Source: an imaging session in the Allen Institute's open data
# Deep in mouse visual cortex, the busiest cells fire between the pictures

A mouse watches a photograph blink on and off. One might expect its primary visual cortex to blink in step, active for the picture and quiet for the grey screen that follows. In the patch of deep cortex described here, a quarter of the excitatory cells did just that. But the ten most active cells all did the opposite. They fired mainly once the picture had gone.

These cells belonged to a group that made up 23% of the population and produced 64% of its detected activity during the task. Some answered the disappearance of particular pictures. Others climbed through the grey until the next picture shut them down. Between them they filled four pauses in five with activity that depended on what had just been seen and on how long ago it had vanished.

## The circuit and the experiment

Primary visual cortex receives the retinal image by way of the thalamus. Its deep pyramidal cells combine that input with signals from the layers above, and provide much of its output to the rest of the brain. The cells here lay 375 micrometres below the surface, probably in upper layer 5, although only the depth is known. They carried the calcium indicator GCaMP6f and were imaged 31 times a second in one three-month-old male mouse. Of 188 outlined cells, 23 largely echoed a stronger neighbour and were set aside, leaving 165.

For an hour, one of eight natural pictures flashed for 0.25 seconds, followed by 0.5 seconds of grey. The same picture repeated, typically 13 or 14 times, and then changed. A lick within 0.75 seconds of the change earned water. Licking too early, as the mouse did on half of the trials, postponed the change. The mouse knew the pictures from 11 earlier sessions, but this was its first session in which occasional flashes were omitted, 175 in all. Five minutes of grey came before and after the task, and ten showings of a 30-second film ended the recording. The mouse ran on a disc for about three quarters of the task.

“Activity” below means the summed size of detected calcium transients, a measure that favours bursts over single spikes. “Fluorescence” means a cell's brightness after removing the glow of the surrounding mesh of axons and dendrites, the neuropil. Measurements come from this session unless another source is named.

## 1. A minority of cells fills the gaps and dominates the detected activity

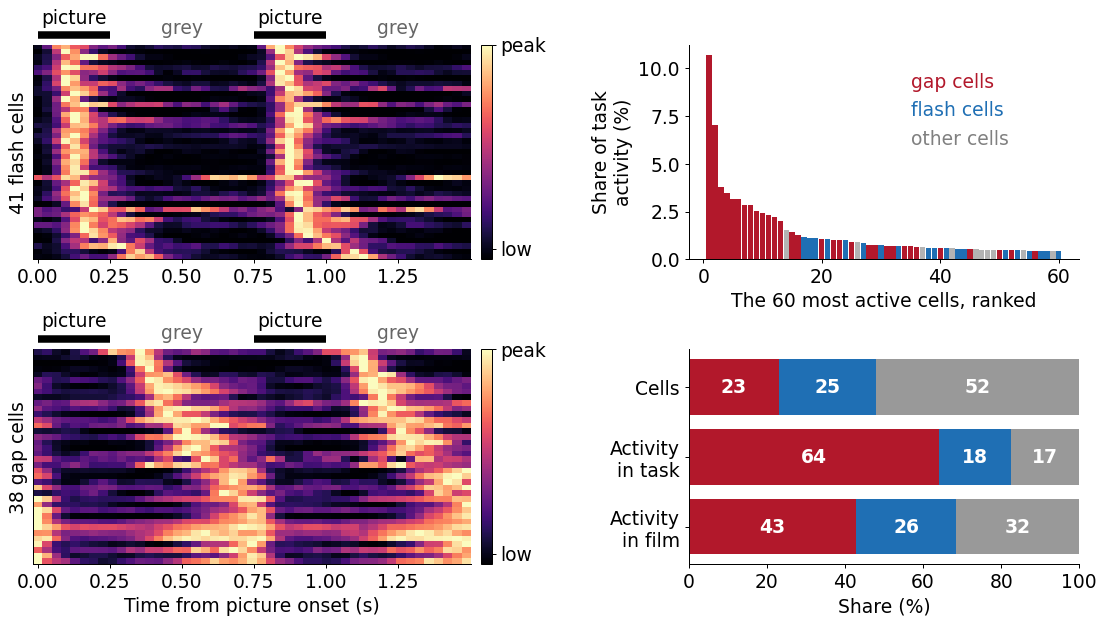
*Left: each row is one cell, scaled to its own peak, with the order set by separate trials. Right: how activity is shared among the cells.*

Forty-one cells, the flash cells, behaved in the textbook way. They began to brighten about 65 milliseconds after a picture appeared, rose by at least 3% for their best picture, and were typically most active at 130 milliseconds. Thirty-two of them answered only one of the eight pictures.

Thirty-eight others, the gap cells, were reliably more active in the grey than during the picture, by a factor of 3.3 as a group. Five of them also answered the onset of some picture. Gap cells supplied 64% of the task's activity, against 18% from flash cells. The top ten supplied 42%, and a single cell 11%. During repeats, the whole population was 22% more active in the grey than during the picture. Without the two busiest cells, or with picture changes included, the two periods came out level.

The preference was stable. All 34 gap cells identified from half of the trials kept it in the other half. It held in every quarter of the hour, at small and large pupil sizes, and whether the mouse ran (3.4-fold) or stood (2.2-fold). The neuropil dimmed during the gap, so it cannot be the source, and sideways brain movement locked to the flashes averaged under 0.3 micrometres.

The dominance does rest on a few very active members. When transients were simply counted, regardless of size, gap cells supplied 51% and flash cells 33%. The typical gap cell was only slightly busier than the typical flash cell, at 2.8 against 2.3 transients a minute. The population's mean fluorescence still peaked with the picture, so total spiking may do so too.

On the long grey screens outside the task, when the mouse mostly stood, gap cells fell to 40% of their task activity. Even so, the typical one was five to six times as active as the typical flash cell, which suggests that they sit closer to firing threshold. Electrode recordings in the same task fit this view: cells suppressed by pictures have higher spontaneous rates and are more common in deep layers (Nitzan and Buzsáki, 2025, Science Advances).

## 2. A missing picture separates two kinds of gap cell

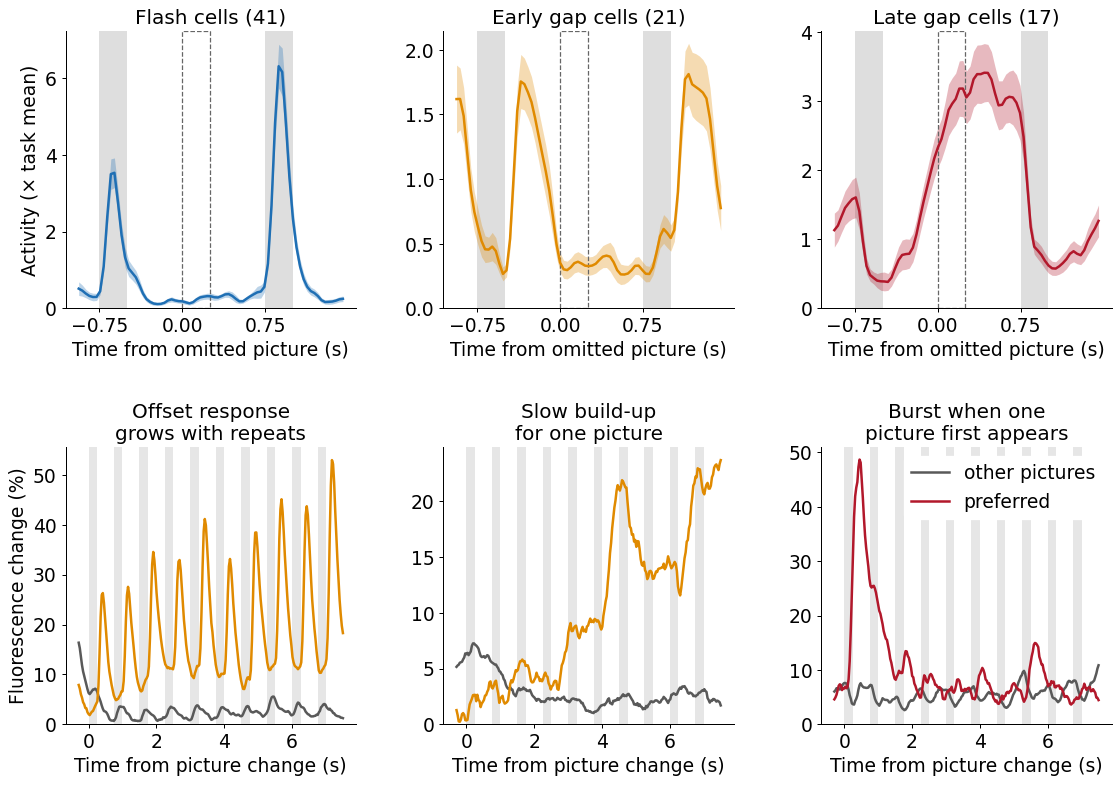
*Top: activity around an omitted picture (dashed outline). Shaded bars mark the pictures shown. Bottom: three unusual gap cells, described in section 4, with their preferred pictures in colour and the others in grey.*

The typical gap cell fired in only one pause in twenty, but it had its own preferred moment, and the order was reproducible between halves of the trials (rank correlation 0.92). Twenty-one early cells peaked 0.07 to 0.33 seconds after the picture vanished. Seventeen late cells peaked from 0.4 seconds onwards, about half of them only as the next picture arrived.

When a picture was omitted, the two groups went opposite ways. Early cells fell to 37% of their activity in the preceding cycle. They did not fire on the beat, because they needed a real picture to disappear. As a group they were no quieter during a picture than during its omission, so they seem to be driven by the offset more than silenced by the picture.

Late cells as a group kept climbing and then held a plateau, averaging 3.1 times their activity in the preceding cycle. Eight cells in the whole population increased significantly during omissions, and seven were late gap cells. The rise depended on what the mouse was doing. It was 4.2-fold for the 123 omissions met at a run, and absent for the 52 met while slow or stopped, mostly around bouts of licking.

The rise looks like a signal of surprise, but the timing argues against it. The climb began about a quarter of a second before the picture was due and continued through that moment without a step. What stands out is the suppression that a real picture imposes. It held late cells at 16% of the level they reached when it failed to come. The simplest mechanism is that each flash inhibits these cells and they recover over about 0.7 seconds. An omission would let the recovery finish and expose a drive that accompanies running.

That mechanism needs no experience of omissions. The increase was present over the first 40 this mouse ever saw (1.8-fold, against about threefold for the last 40), although the cells then reached under a third of their later omission activity. The mouse already knew the rhythm, so learned anticipation remains possible. Nitzan and Buzsáki likewise found uninterrupted ramps in visual cortex. In the upper layers, such ramps are typical of VIP inhibitory cells and rare among excitatory cells (Garrett and colleagues, 2020, eLife). At this depth, a tenth of the excitatory cells belonged to the late group.

## 3. The grey screen carries a fading trace of the last picture

The screen was the same grey after every picture, yet 33 of the 38 gap cells were more active after some pictures than after others. Their tuning was broader than that of flash cells. The best picture accounted for 67% of a typical flash cell's activity, 34% of an early gap cell's and 22% of a late one's. An untuned cell would give 12.5%.

From the population's transients on a single held-out trial, the picture could be identified 65% of the time while it was on, and 50% of the time in the following grey, where guessing would give one in eight. Gap cells alone gave 46%. The pattern in the grey was mostly a different one: a readout trained on the picture period scored only 22% there. Lingering calcium from the flash cells therefore does not explain it.

The trace faded quickly. Accuracy was 31% in the last quarter second of a normal gap and 25% in the first quarter second of an omission. After that it fell to 19%, at the edge of what shuffled labels produced.

The task requires the mouse to bridge half a second of grey, and these cells hold information that could do so. Its decay suggests an after-effect, such as a rebound from picture-specific inhibition or a response to the local change in brightness at offset. Nothing here shows that the mouse used it.

## 4. A few cells depend on how long a picture has been repeating

Repetition lowered the activity of 39 of the 41 flash cells, although the typical fluorescence response to the best picture shrank by only a fifth. Some gap cells did the reverse. One answered the disappearance of two particular pictures, and its fluorescence step grew from 19% over the first three flashes to 32% by the eighth to tenth. It also grew when the mouse ignored the change and kept running, so recovery from stopping or drinking is not the cause.

A second cell, 89 micrometres away, also grew with repetition. It favoured the offsets of the same two pictures and, like the first, answered the onset of a third. The two fluctuated together from flash to flash (correlation 0.56), which suggests shared input.

Another cell built up about sixfold over ten flashes of one picture, though erratically enough that the evidence is marginal. A fourth, normally a late gap cell, gave a large burst on 19 of the 31 occasions when one particular picture first appeared. It did so on only 4% of that picture's repeats and 3% of changes to other pictures.

These cells were picked out for being unusual and are only examples. Other work shows that pyramidal cells in visual cortex can either weaken or strengthen under sustained stimulation, depending on which inhibitory cells control them (Heintz and colleagues, 2022, Nature Communications). Inhibition that tires with repetition is a plausible guess for the growth seen here.

## 5. The cortex encoded pictures that the mouse ignored

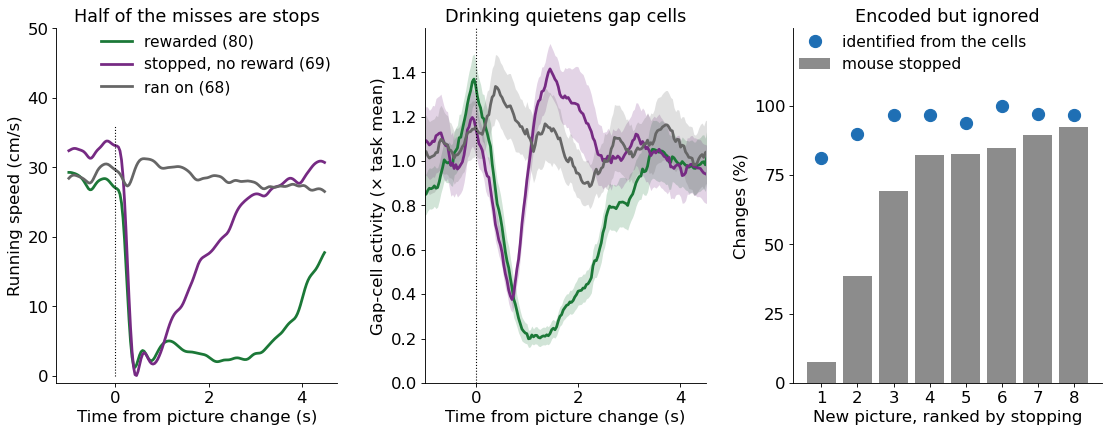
*Left and middle: changes that arrived while the mouse was running, grouped by outcome. Gap-cell activity is smoothed over one flash cycle. Right: stopping and neural identification for each picture.*

By its licks, the mouse did poorly, catching 92 of 248 changes. Its legs gave a different account. It braked before every rewarded lick made from a run, starting about 0.17 seconds after the change and halving its speed by 0.25 seconds. It also braked on 69 of the 137 misses that arrived while it ran, compared with 11% of ordinary repeats. On 47 of those misses it licked just too late, typically at 0.80 seconds. Between minutes 10 and 35 it earned water on only 16% of changes, yet stopped for 58% of those it met while running.

The real failures were concentrated on two pictures. The mouse stopped for 2 of 27 changes to one and 10 of 26 changes to the other, against 84% for the remaining six. The cells distinguished both well. Fluorescence in the first quarter second, a more sensitive measure than detected transients, identified these pictures on 81% and 90% of changes. Those were the two lowest scores, but far above chance. Across all pictures, identification was correct on 90% of the changes that the mouse ran through and 98% of those it stopped for.

Encoding a picture is not the same as marking it as new, however. Outside the gap group, changes that the mouse ran through evoked 1.4 times the fluorescence response to a repeat, against 1.8 times for those it stopped for. A difference was present before braking began. On single trials the link was weak: for a given picture, early population activity separated stopping from running on with a score of 0.61, where 0.5 is chance and 1 is perfect.

The ignored pictures thus reached this patch of cortex, but with a fainter mark of change. The failure could have begun in the visual pathway, or in the circuits that read and value its signals.

## 6. Drinking quietens both sets of cells

In the flash cycle just after a reward, gap cells dropped to about 20% of their activity during running, and 35 of the 38 declined. Flash cells dropped to 18% of their usual activity, although their fluorescence response only halved. Gap cells recovered over about three seconds as the mouse finished drinking. Only one cell in the field brightened reliably by more than 2% during that time.

Standing still explains part of the drop, since quiet standing left gap cells at 56% of their running level. Braking for a repeat without licking did not lower them at all. When the mouse stopped for a change and got no water, they dipped at first, whether or not a lick was detected, but rebounded within about a second as it set off again. The drop therefore starts without water and lasts longer with it.

The tissue slid sideways by about 4 micrometres during drinking. Loss of focus is an unlikely cause of the drop, because the typical cell's resting brightness changed by under 1% and larger shifts brought no deeper fall.

The pupil narrowed by 5% during drinking. A guess is that preparing to lick and then drinking briefly withdraw an arousal-related drive that keeps these cells near threshold. Licking, reward and arousal cannot be separated here.

## 7. After an eye movement, an old picture can evoke a fresh response

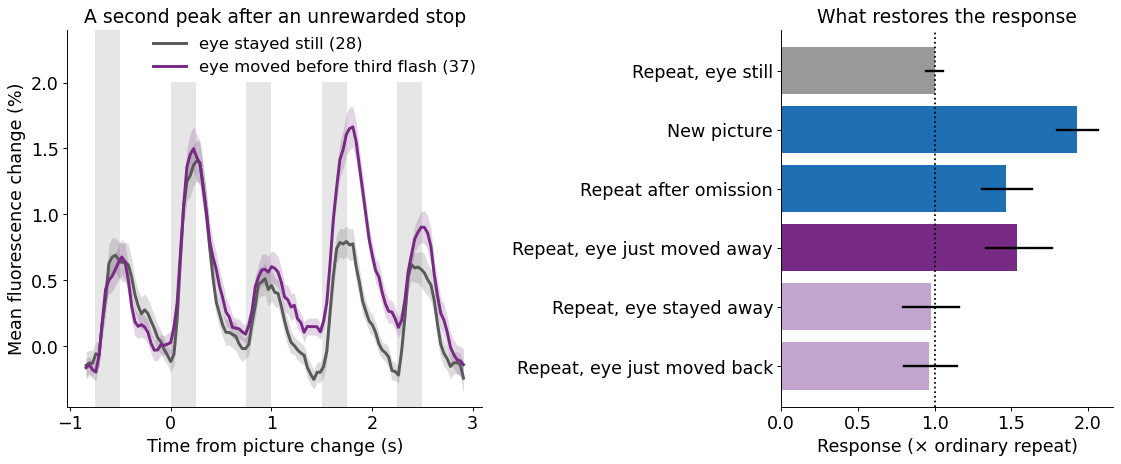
*Fluorescence of the 127 cells outside the gap group. Shaded bars mark pictures; black lines on the right show 95% confidence intervals.*

As expected in this task, a new picture evoked a larger response than a repeat, by a factor of 1.9 in fluorescence. A repeat that followed an omission evoked 1.5 times the usual response. Both fit adaptation that is specific to the picture and wears off with time. The mouse may have been partly fooled by this recovery: it braked for 29% of the flashes after an omission, but for only 5% of the omissions themselves.

The surprise came after unrewarded stops. The cells responded to the change, settled, and then responded strongly again to the third flash, although the picture was the same. This could be mistaken for a signal of missing reward. But on 37 of 65 such trials the eye had just jumped to a new position. On those trials the response was 2.1 times an ordinary repeat, as large as for a real change. When the eye stayed still it was only 1.3 times.

The pattern held across the session. The first repeat after the eye left its usual position evoked 1.5 times the normal response (130 flashes). The boost in fluorescence was gone if the eye stayed there. It was also absent when the eye moved back, although detected activity then nearly doubled.

This is what one would expect if adaptation is tied to position on the retina. A displaced picture falls on rested inputs, while a returning one finds its old inputs still adapted. The evidence is incomplete, however. Nine in ten outward shifts came when the mouse had just been stationary, and most came with pupil widening. With the eye still, neither setting off again nor widening gave much boost (1.1 times each), but too few shifts came alone to show that a shift is enough. Eye movements also send a non-visual signal to this area through the pulvinar nucleus of the thalamus (Miura and Scanziani, 2022, Nature), which may contribute.

## 8. Half the cells have little to say about the repeating pictures

Eighty-six cells, 52%, were neither flash cells nor gap cells. Eighteen of them responded when a particular picture was new, and 26 responded repeatably to moments in the film, with six doing both. During the film, with the mouse mostly standing still, this group was three times as active as in the task and twice as active as on the grey screen just before. Activity was also spread more evenly: the gap cells' share fell from 64% to 43%.

That left 48 cells, 29% of the population, with no clear response to anything shown, or roughly 20 to 70 by looser or stricter criteria. Most were demonstrably alive, since 40 of the 48 brightened by more than 30% at some point. Nearly all carried faint stimulus-locked signals that were too small to tell from leftover neuropil, so their silence is relative to what calcium imaging can detect. Narrow tuning is one likely explanation, as eight pictures and one short film sample very little of the visual world.

## What the session suggests

Each flash seems to do three things to this deep circuit. Its onset excites a few sharply tuned cells, whose response shrinks with repetition and recovers with a new picture, a pause or perhaps a shift of gaze. Its offset drives a second set, which briefly carries the picture's imprint. It also suppresses a third set, which climbs back through the grey and, in a running mouse, keeps climbing if the next picture fails to come. A target listening to these cells would receive about as much burst activity per second in the grey as during the pictures.

This is one plane in one mouse on one day, and inhibition was inferred without being recorded. Whether gap cells are a distinct class of output neuron, and whether training made them so prominent, remain open questions.

